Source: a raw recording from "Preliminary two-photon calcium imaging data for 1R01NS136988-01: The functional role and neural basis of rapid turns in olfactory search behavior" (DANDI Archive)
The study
GLNO neurons carry self-motion information through the paired noduli of the fly's central complex to the EPG compass neurons, which track heading. The collection images GLNO neurons in tethered flying flies during mechanical or visual stimulation simulating rotation at different speeds, to study how mechanosensation helps estimate self-rotation during rapid turns (saccades).

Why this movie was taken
It is one session of many, from a mechanosensory session with a 3-day-old female Drosophila (sub-07; UAS-GCaMP7f;UAS-tdTomato x Gal4-R76E11). The two noduli lie one above the other; which is the fly's left is not stated. Left panel: GCaMP7f, brighter with calcium. Right panel: tdTomato, an activity-independent reference, same field. The file's channel labels appear swapped, so channels were assigned from their dynamics. The excerpt lasts 59.67 s: 157 frames, about 0.38 s apart, each averaging 6 raw frames, so faster changes are blurred. Background was subtracted and frames smoothed; contrast is fixed, set separately for each panel. Motion and bleaching are not corrected. Stimulus times, wing movements and scale are not given; the image may be rotated or mirrored.

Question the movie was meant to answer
Does GLNO calcium in each of the two noduli change during a mechanosensory session, and how do the two compare over time, relative to the tdTomato reference?

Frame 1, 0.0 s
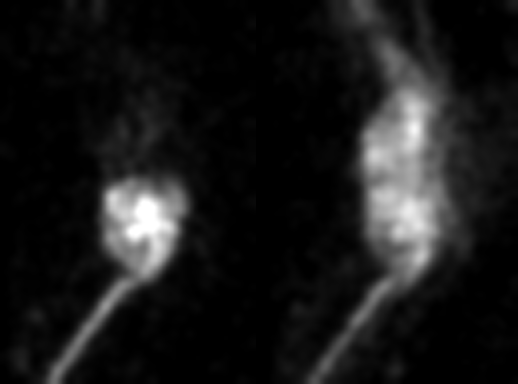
GLNO neurons gather signals in the lateral accessory lobe and gall and send boutons to the nodulus of the same side (PMC6283239), one nodulus lying on each side of the midline. In other work, their targets there include PEN neurons (PMC9477501), which shift the EPG heading bump as the fly turns, so unequal drive to the two noduli could tell the compass which way, and perhaps how fast, the fly is rotating. The session probes whether mechanical stimulation, without a real turn, changes that left-right balance. GCaMP7f reports calcium, a proxy for spiking and presynaptic activity, and tdTomato shows where the axons are whether or not they are active.

At the start the two sides are sharply unequal. Calcium is high in the lower nodulus, strongest in a branched core of its arbor and visible in the neurite entering it, while the upper nodulus is barely above background. tdTomato looks about equal in the two, but the lower nodulus also carries GCaMP light leaking into that channel; without it the upper side has clearly the stronger label. Missing axons or weak labelling therefore do not explain the quiet side. Its GLNO axons are present but at low calcium. The imbalance could reflect simulated rotation, the fly's own steering in flight, or a standing bias. Without stimulus times, one frame cannot separate these.

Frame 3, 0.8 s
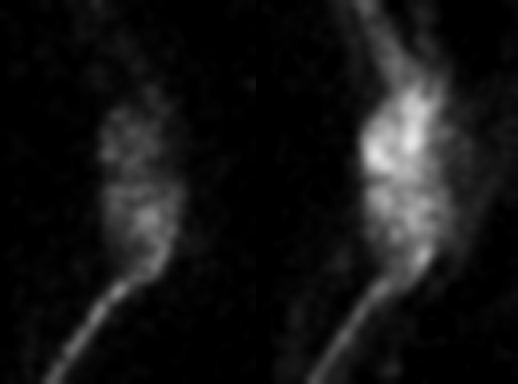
The GLNO axons in the lower nodulus are shutting down from their active state, and the left-right imbalance is collapsing. Their calcium drops by more than half within 0.8 s, already well down by 0.4 s, and fades across the whole arbor, including the branched core. That speed suggests excitatory drive fell away or inhibition arrived, leaving pumps and buffers to clear calcium. GCaMP7f's own decay sets part of the pace, so spiking may have dropped faster. The entering neurite dims much less, so the fall begins in the terminals, where calcium had been entering.

The upper nodulus rises modestly by 0.8 s and now approaches its partner. Opposite changes would fit push-pull rotation coding. The tdTomato channel also brightens a little above and dims below, but in about the same proportion to the calcium change on both sides, which fits GCaMP light leaking into that channel rather than movement of the tissue. Both calcium changes are therefore probably real. A fixed bias is now less likely than a transient signal, from stimulus or steering.

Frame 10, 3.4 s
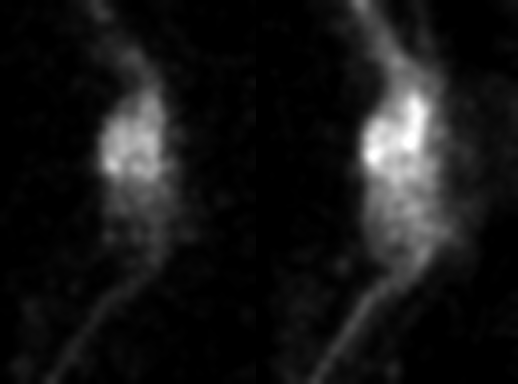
The GLNO pair has reversed its balance, and the upper nodulus is now the active side. Its calcium more than doubles in a single step by 1.1 s, then holds with only small fluctuations through 3.4 s. The lower nodulus sinks further and stays low. The tdTomato change is small and matches leaked GCaMP light, so tissue shift does not explain the upper rise, although the upper side also holds more label, which exaggerates the absolute difference between sides.

A fast switch followed by a plateau suggests sustained drive to one side, with release of excitation or active inhibition on the other. This strengthens the push-pull reading. In walking flies, PEN calcium flip-flops between the two noduli as the fly turns one way and the other (PMC5440168), so a GLNO reversal like this one probably brings PEN neurons the opposite turn signal. Simulated rotation and the fly's own steering both remain possible.

The neurites lag their terminals: the lower one keeps dimming to 3.4 s, long after its arbor emptied, while the upper fibres become clearer from 1.5 s. Neurite calcium probably changes more slowly.

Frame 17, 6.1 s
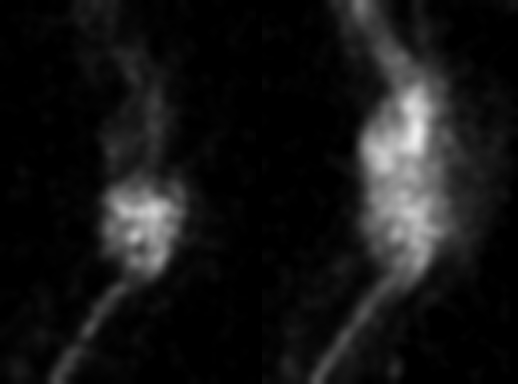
The GLNO pair switches sides again, this time through a shared quiet period. Upper-nodulus calcium declines from 3.4 to 4.6 s and is low by 5.4 s, yet the lower nodulus stays low through 5.7 s. Between 5.7 and 6.1 s the lower arbor jumps to high calcium while the upper falls slightly further. Losing activity on one side therefore does not immediately release the other, so simple mutual disinhibition is unlikely to be enough. New excitation probably reached the lower side, perhaps with added inhibition above. The return to the starting imbalance fits alternating turn-related signals separated by a neutral phase, from stimulus or steering.

The lower neurite brightens with its terminals, while the upper fibre outlasts its arbor's decline, so neurite lag is clearer during decay than onset.

The tdTomato balance again follows calcium by the amount expected from GCaMP leak, so the labelled axons themselves have probably not moved much.

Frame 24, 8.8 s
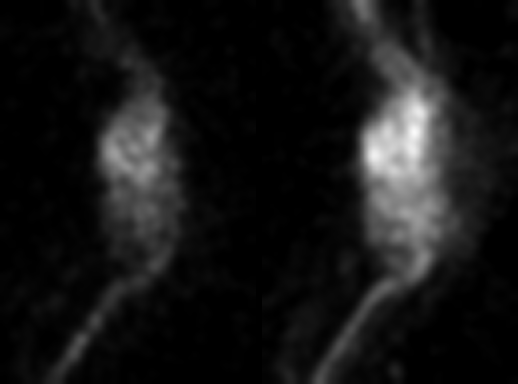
The GLNO pair holds the lower-side signal for about 2 s, then hands activity directly to the upper nodulus. Lower calcium peaks around 6.5 s, loses about half of that rise by 7.3 s and recovers by 7.7 s, so its drive probably weakened and returned rather than simply adapting. Between 8.0 and 8.4 s it falls sharply as the upper arbor rises, leaving the two nearly equal. By 8.8 s the upper leads and the lower dims further, while its neurite again outlasts the terminals.

The near-simultaneous opposite changes support push-pull input. Unlike the previous switch, no shared quiet phase is resolved, so a neutral gap is not a fixed part of each reversal. This switch resembles the one near 0.8 s, about 7.6 s earlier. That hints at a repeating stimulus, but one recurrence cannot exclude steering.

Upper tdTomato brightens and lower tdTomato dims by the proportion expected from GCaMP leak, so the reversal owes little to tissue movement.

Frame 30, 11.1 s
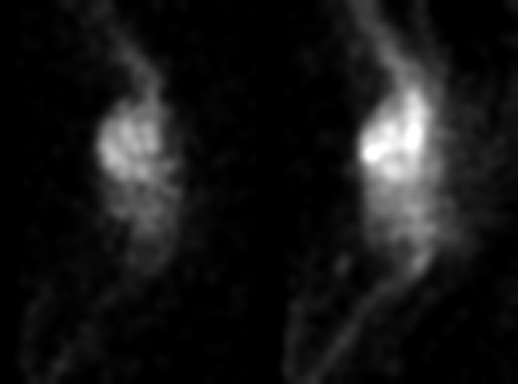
The GLNO pair drops the upper-side signal after about a second, falls silent on both sides, then reactivates the same side. Upper-nodulus calcium falls by 9.2 s, leaving the two about equal, and both are at their dimmest by 10.3 s. tdTomato still fills both noduli, so this is a real loss of activity. In one step by 10.7 s the upper arbor jumps to high calcium, and it holds or strengthens slightly at 11.1 s while the lower stays weak.

A quiet gap therefore need not lead to a side switch. The two sides can lose drive together, so push-pull input is probably layered on shared excitation. The early collapse also weakens the 7.6 s repeat suggested earlier, because the first upper plateau lasted over 2 s.

tdTomato shows the lower neurite fading and another fibre appearing at reactivation, so the tissue shifted. That shift explains part of the neurite's calcium dimming, but upper tdTomato brightens too little to explain the jump. The fly may have moved as the drive returned.

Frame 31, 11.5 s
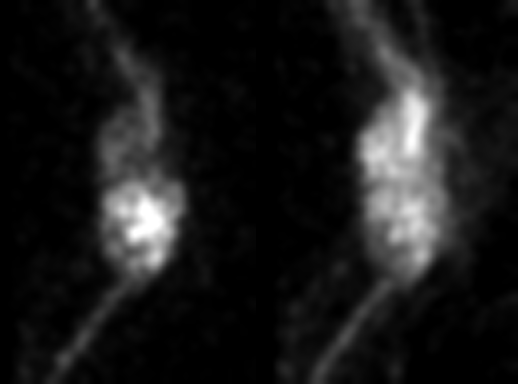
The GLNO pair makes its fastest reversal so far, with activity jumping from the upper nodulus to the lower within one 0.38 s interval. Lower calcium rises several-fold, strongest again in the branched core seen at the start, so the same part of the arbor probably dominates each time this side is driven. Upper-arbor calcium falls by more than half while its entering fibre stays visible, again outlasting the terminals.

Such a quick loss suggests upper spiking stopped almost at once, probably through withdrawn excitation or added inhibition as the lower side was excited. The renewed upper drive lasted under a second, so it may reflect a brief turn signal. Irregular dwell times weaken a fixed stimulus rhythm but do not rule out a varied one.

The lower neurite sharpens again in tdTomato as the focus recovers. The opposite brightening and dimming of tdTomato in the noduli themselves fits GCaMP leak, so the calcium reversal is not made by that focus shift.

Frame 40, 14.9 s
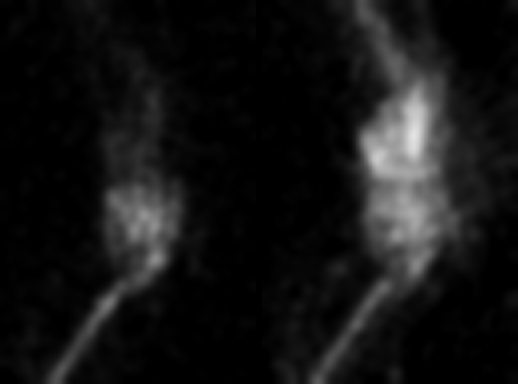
The GLNO pair holds its lower-side signal for over 2 s, then lets it run down without handing activity to the upper nodulus. Lower-arbor calcium stays high through 12.6 s, dips at 13.0 s and recovers by 13.8 s, then falls to well under half by 14.9 s. The rebound suggests renewed drive rather than steady adaptation. tdTomato in the noduli dips with calcium only as much as GCaMP leak predicts, so focus does not explain the dip.

The upper nodulus loses most of its remaining calcium by 12.2 s and stays near background as the lower side declines. This again argues against simple release from mutual inhibition: the upper side probably needs its own excitation.

The lower neurite brightens after its terminals, by 12.2 s, and outlasts them at 14.9 s, while its tdTomato changes much less, so neurite lag can appear at onset too. The final fall in the lower arbor is likewise a calcium change rather than a movement of the tissue.

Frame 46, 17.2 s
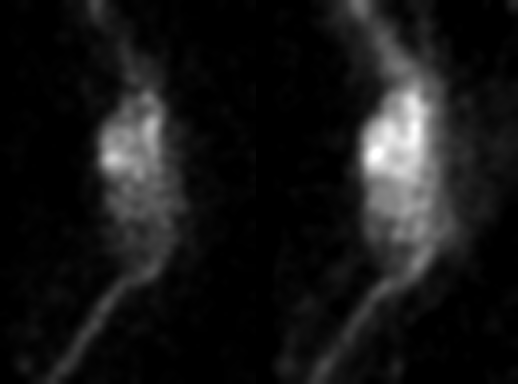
The GLNO pair gives one more brief burst on the lower side, then passes activity to the upper nodulus. Lower calcium is still reduced at 15.3 s, jumps across the whole arbor by 15.7 s while the upper stays near background, and is already falling at 16.1 s as the upper side rises. The upper leads by 16.4 s and climbs further to 17.2 s while the lower drains. The earlier rundown was therefore a lull in lower drive, not its end.

This mirrors 10.7 to 11.5 s, when the upper side fired briefly after a lull and then activity reversed. Brief drive followed by opposite drive could reflect a stimulus sequence or a turn and counter-turn by the fly. This handover is slower, with both sides active at 16.1 s, so excitation probably builds gradually above while lower calcium clears.

Upper fibres again brighten after their arbor. The lower neurite's tdTomato fades briefly at the burst, so the focus slipped then, but upper tdTomato follows calcium only as GCaMP leak predicts, so movement does not create the reversal.

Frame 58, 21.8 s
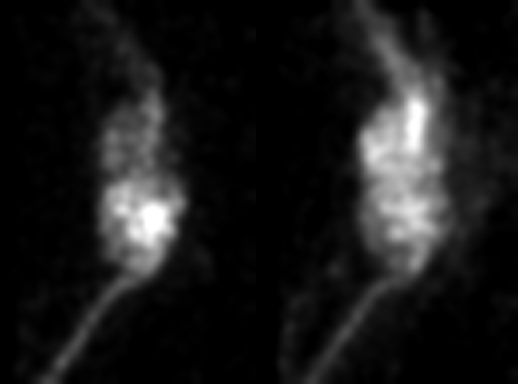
The GLNO pair repeats part of an earlier sequence: upper-side drive, a lull, renewed upper drive, then reversal to the lower nodulus. Upper calcium is high at 18.0 s, declines by 18.7 s and reaches a partial low at 19.9 s, while the lower side stays weak. The upper arbor jumps again at 20.3 s. By 21.0 s the two sides are about equal, and at 21.4 s both are strongly active together. By 21.8 s the lower arbor leads clearly, led by its usual core, with some upper calcium remaining.

This resembles 9.2 to 11.5 s, but the lull is shallower and the handover passes through co-activation, so lower excitation probably arrived while upper drive continued. Both noduli can evidently be driven at once. As in that episode, the lower neurite fades in tdTomato and another fibre appears at reactivation; tissue movement may accompany this drive. Lower tdTomato later brightens as GCaMP leak predicts.

Lower-to-upper handovers began near 0.4, 8.4 and 16.1 s, about 7.6 s apart, but the upper side also reactivated alone at 10.7 and 20.3 s. A repeated stimulus is possible, and so is steering.

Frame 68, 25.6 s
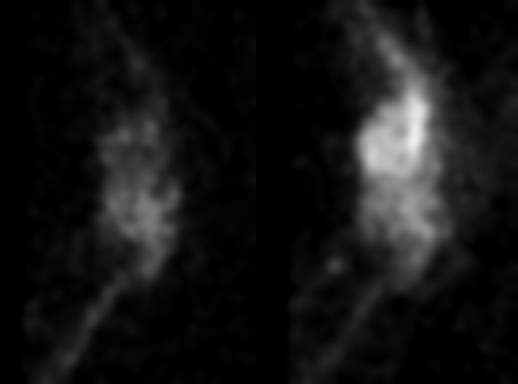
The GLNO pair sustains its longest fully visible lower-side signal so far, then cuts it off. The lower arbor stays high from 21.8 to 24.9 s, brightest near 22.2 s and almost as strong to 23.7 s, then falls well below half by 25.6 s. A slight sag before the collapse suggests that drive was maintained, then withdrawn or inhibited, rather than slowly adapting away.

The upper nodulus keeps some calcium until 23.7 s and loses most of it by 24.5 s, while the lower is still active. Partial co-activity for about 2 s suggests graded push-pull, not an all-or-none switch. The slight upper return at 25.6 s is too small to establish a new handover.

The lower neurite's tdTomato fades strongly from 25.2 s and the lower arbor's own label dims a little, so tissue movement exaggerates the fall but is too small to explain it. A strict 7.6 s repeat would have put a handover near 23.8 s; the lower side instead stayed high for over a second longer, which counts against a fixed rhythm.

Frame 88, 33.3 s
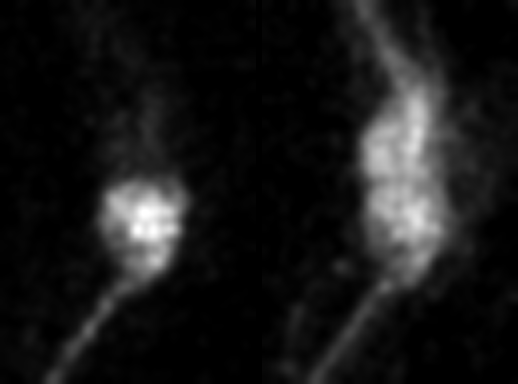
The GLNO pair switches sides in quick succession, with strong bursts on both sides, before committing to the lower nodulus. The upper arbor fires at 26.0 s, the lower at 26.8 s, and the upper again from 27.5 to 28.3 s, reaching its strongest level so far. After a weak shared moment near 29.1 s, the lower rises at 29.5 s, the upper jumps back to full strength at 29.8 to 30.2 s, and the lower leads at 30.6 s. Smaller swings follow until both are weaker at 32.1 s. Several of these dwell times are under a second, so drive is changing direction about as fast as the indicator can follow. That pace could suit brief turns, a rapidly varied stimulus, or both; the intermediate levels between bursts may partly be calcium still clearing.

The lower arbor then climbs in two steps, at 32.9 and 33.3 s, led by its usual core, while the upper drops below its level in the preceding lull. That paired change suggests lower excitation with inhibition, or loss of baseline drive, above. tdTomato also looks nearly even between noduli, as GCaMP leak from the lower side predicts.

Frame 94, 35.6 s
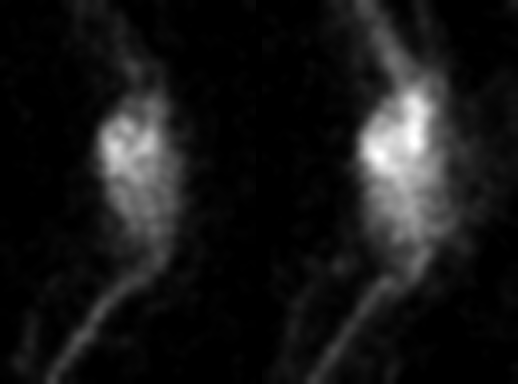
The GLNO pair holds its strong lower-side signal for about 1.5 s, then hands activity to the upper nodulus through a balanced state. The lower arbor stays high through 34.8 s while the upper remains barely above background, so lower drive persists with little adaptation. By 35.2 s lower calcium has lost nearly half of its rise and the upper has climbed close to it; by 35.6 s the upper clearly leads and the lower has dimmed further. The drop in lower spiking was probably abrupt, with residual calcium clearing as upper excitation built. The lower neurite again outlasts its terminals.

Upper tdTomato brightens and lower dims during the handover by the proportion expected from GCaMP leak. At 34.8 s the lower neurite does fade in tdTomato and another fibre appears, just before calcium switches. Such tissue movement therefore does not mark reactivation of the same side alone; it may accompany body movement around changes in turn drive.

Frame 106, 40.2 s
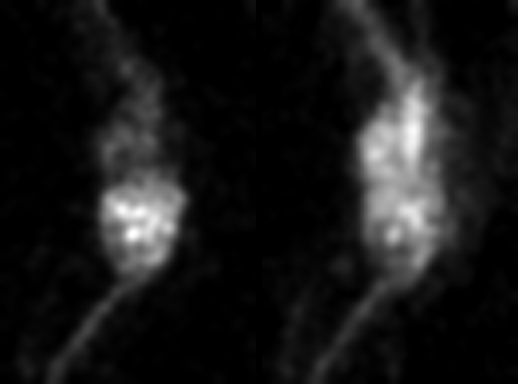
The GLNO pair lets its upper-side signal run down unevenly, renews it briefly, then reverses strongly to the lower nodulus. Upper calcium peaks at 36.3 s, weakens by 37.1 s with a slight recovery at 37.9 s, and falls again to a low at 39.0 s. The lower arbor also drains to its dimmest, so loss of upper drive again does not release its partner. In one step at 39.4 s the upper arbor is strongly active once more, its brightest so far. By 40.2 s the lower is several-fold brighter, led by its usual core, and the upper keeps only weak calcium.

This lull, renewed upper drive and reversal resembles the episodes ending at 11.5 and 21.8 s. The recurrence suggests a repeated stimulus or a stereotyped turn and counter-turn, although the depth and length of the lull differ each time. In tdTomato, the lower neurite again fades and the second fibre and a nearby spot appear at reactivation, so tissue moves then. The later shift in reference balance toward the lower side fits GCaMP leak.

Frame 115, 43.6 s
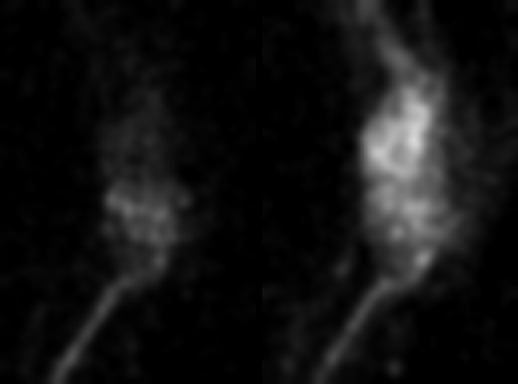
The GLNO pair sustains the lower-side signal for about 2.5 s, then lets it collapse without activating the upper nodulus. Apart from a short dip at 41.7 s, lower calcium builds rather than sags, peaking in the usual core at 42.1 to 42.5 s, so drive was probably maintained or increased with little adaptation. It eases by 42.8 s and is far below half by 43.6 s. The upper nodulus loses its leftover calcium over the first second or so and stays near background, again showing that release from its partner is not enough to excite it.

The lower neurite brightens after its terminals and is still bright at 43.6 s, probably because its calcium clears more slowly.

Lower tdTomato dims at the end by about the amount GCaMP leak predicts, so the fall needs no tissue movement. Similar lower plateaus ran down near 14.9 and 25.6 s; the first was followed by a lower burst and the second by an upper one. This could therefore be another lull in a changing sequence, from stimulus or steering.

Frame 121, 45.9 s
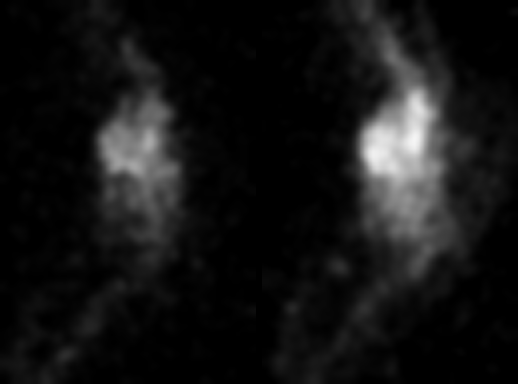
The GLNO pair gives one brief, moderate burst on the lower side, then hands activity to the upper nodulus through a weak, balanced state. Calcium first rises modestly on both sides by 44.0 to 44.4 s, suggesting shared excitation. By 44.8 s the lower arbor has climbed stepwise to about two thirds of its recent peak, led by its usual core, while the upper dims, as if push-pull input then split the pair. Lower calcium loses more than half of its rise by 45.1 s, the sides are about equal to 45.5 s, and the upper clearly leads by 45.9 s.

Plateau, lull, lower burst and upper handover resemble the sequence from 11.5 to 17.2 s, with the burst again 4 to 5 s after the plateau began. The burst is smaller and follows a shared rise this time, so one loose recurrence does not establish a repeated stimulus or stereotyped steering.

The lower neurite fades in both markers as another fibre appears in tdTomato, so tissue movement hides its calcium lag. Upper tdTomato brightens far less than calcium.

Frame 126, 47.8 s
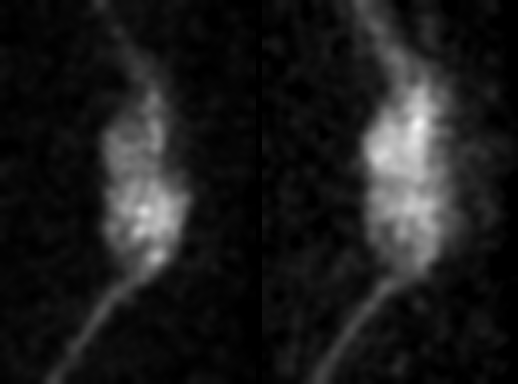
The GLNO pair eases its upper-side signal and then adds lower-side activity while the upper side is still active. Upper calcium loses about a third of its rise between 45.9 and 46.3 s, then stays at an intermediate level while the lower arbor is dim. The lower rises gradually, and the sides are about equal at 47.4 s. By 47.8 s the lower arbor has roughly doubled, led by its usual core and the point where its neurite enters, while the upper keeps moderate calcium. New lower excitation probably arrived without fully silencing the upper side, which fits graded drive.

After the similar handover at 17.2 s, the upper side held longer and renewed before reversing; here it lasts about 2 s with no clear second burst, so the sequence is not repeated exactly.

The lower neurite sharpens in both markers before its terminals activate, so tissue movement explains its return. The upper arbor's own label dims slightly as the tissue shifts, so upper calcium may be a little under-read, but this is too small to explain the lower jump.

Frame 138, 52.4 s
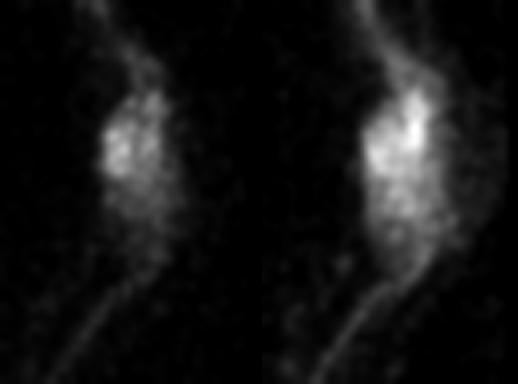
The GLNO pair alternates quickly, with one strong lower-side burst between two upper-side signals. The lower lead at 47.8 s lasts a single sample: the upper arbor leads again by 48.2 s and is strong to 49.0 s. Both sides are at intermediate, about equal levels at 49.3 s. By 49.7 s the lower arbor is high, and by 50.1 s the upper has fallen near background, unlike the shared activity at 47.8 s. Lower excitation probably came with inhibition, or loss of drive, above, so the strength of push-pull varies between bursts.

The lower terminals lose well over half their calcium by 50.9 s, leaving the pair balanced. The upper leads by 51.3 s and holds to 52.4 s as the lower drains. The lower neurite is still bright at 50.9 s, then fades while tdTomato keeps it visible, so this lag is mainly slower calcium clearance.

The tdTomato balance swings with each exchange, but in the proportion expected from GCaMP leak. The short, uneven dwell times fit varied stimulation or steering better than a fixed rhythm.

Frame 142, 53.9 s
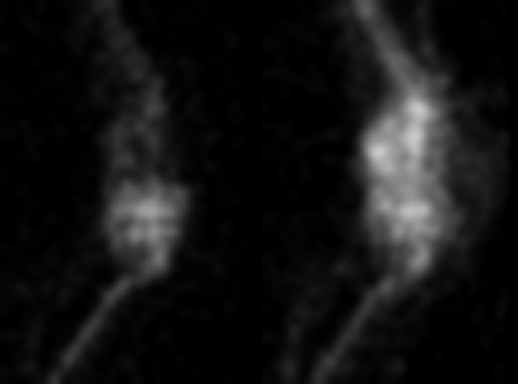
The GLNO pair lets its upper-side signal wane, passes through a weak balanced state, then switches to the lower nodulus. Upper calcium steps down from 52.8 to 53.6 s, and upper tdTomato falls only as GCaMP leak predicts. At 11.5 s the same arbor lost more than half its calcium within one interval, so clearance alone probably does not set this slower pace; spiking more likely tapered, as in a turn signal winding down. The entry region of the upper arbor again outlasts the rest.

The lower side rises slightly by 53.6 s, then climbs sharply to a moderate level by 53.9 s, led by its usual core, as the upper dims further. Its neurite brightens in the same step without a matching tdTomato gain, supporting little lag at this onset. No renewed upper burst precedes this reversal, unlike those at 11.5, 21.8 and 40.2 s, so that burst is not a required step.

The tdTomato shift toward the lower core follows calcium as leak would, so the switch does not depend on tissue movement.

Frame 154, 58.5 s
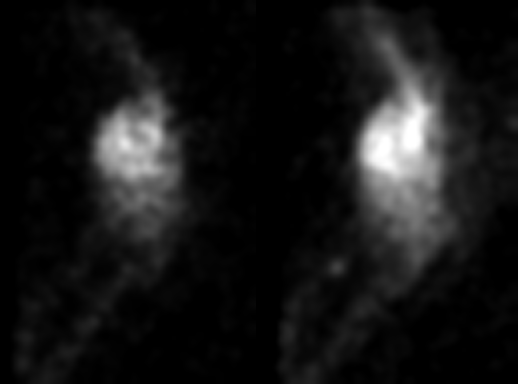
The GLNO pair keeps the lower side in the lead for almost 4 s, but at changing strength, then switches strongly to the upper nodulus. Lower calcium dips slightly at 54.7 s, jumps at 55.1 s to a peak at 55.5 s, runs down to a low level by 57.0 s and recovers partly at 57.4 to 57.8 s. The upper stays weak throughout, so graded lower drive, perhaps tracking turn speed, can wax and wane without releasing its partner.

The sides are about equal at 58.1 s. By 58.5 s the upper arbor has jumped several-fold from near background to a level matching its strongest in the minute so far, and the lower is close to its floor. New upper excitation probably arrived as lower drive was withdrawn or inhibited.

Upper tdTomato brightens clearly, mostly as GCaMP leak predicts. The lower neurite also blurs in both markers as another fibre appears, so tissue movement inflates this switch a little and hides any neurite lag, but the upper calcium gain is far larger.

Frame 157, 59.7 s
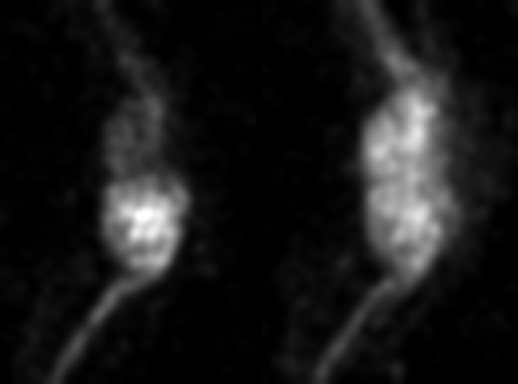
The GLNO pair drops the upper-side signal within about a second and reverses strongly to the lower nodulus. Upper calcium falls from 58.5 s and is about half gone by 59.3 s, when it still leads a lower arbor that has barely risen. At 59.7 s the lower arbor jumps several-fold, led by its usual core, as the upper dims further. Upper drive was probably withdrawn first, with lower excitation arriving abruptly afterward.

The lower neurite sharpens in both markers before the lower arbor activates, so the tissue is returning to position and slightly exaggerates the upper fall. The neurite's later calcium gain exceeds its tdTomato change, supporting little lag at this onset.

Across the minute, the noduli mostly alternate (correlation about -0.6), but shared lulls and moments of co-activity point to graded push-pull input over partly shared excitation, rather than a strict toggle. The tdTomato swings that accompany these switches are mostly GCaMP leak, and the labelled axons themselves stay nearly constant, so movement cannot account for them. Whether stimulus or steering drives them remains unresolved without their timing.

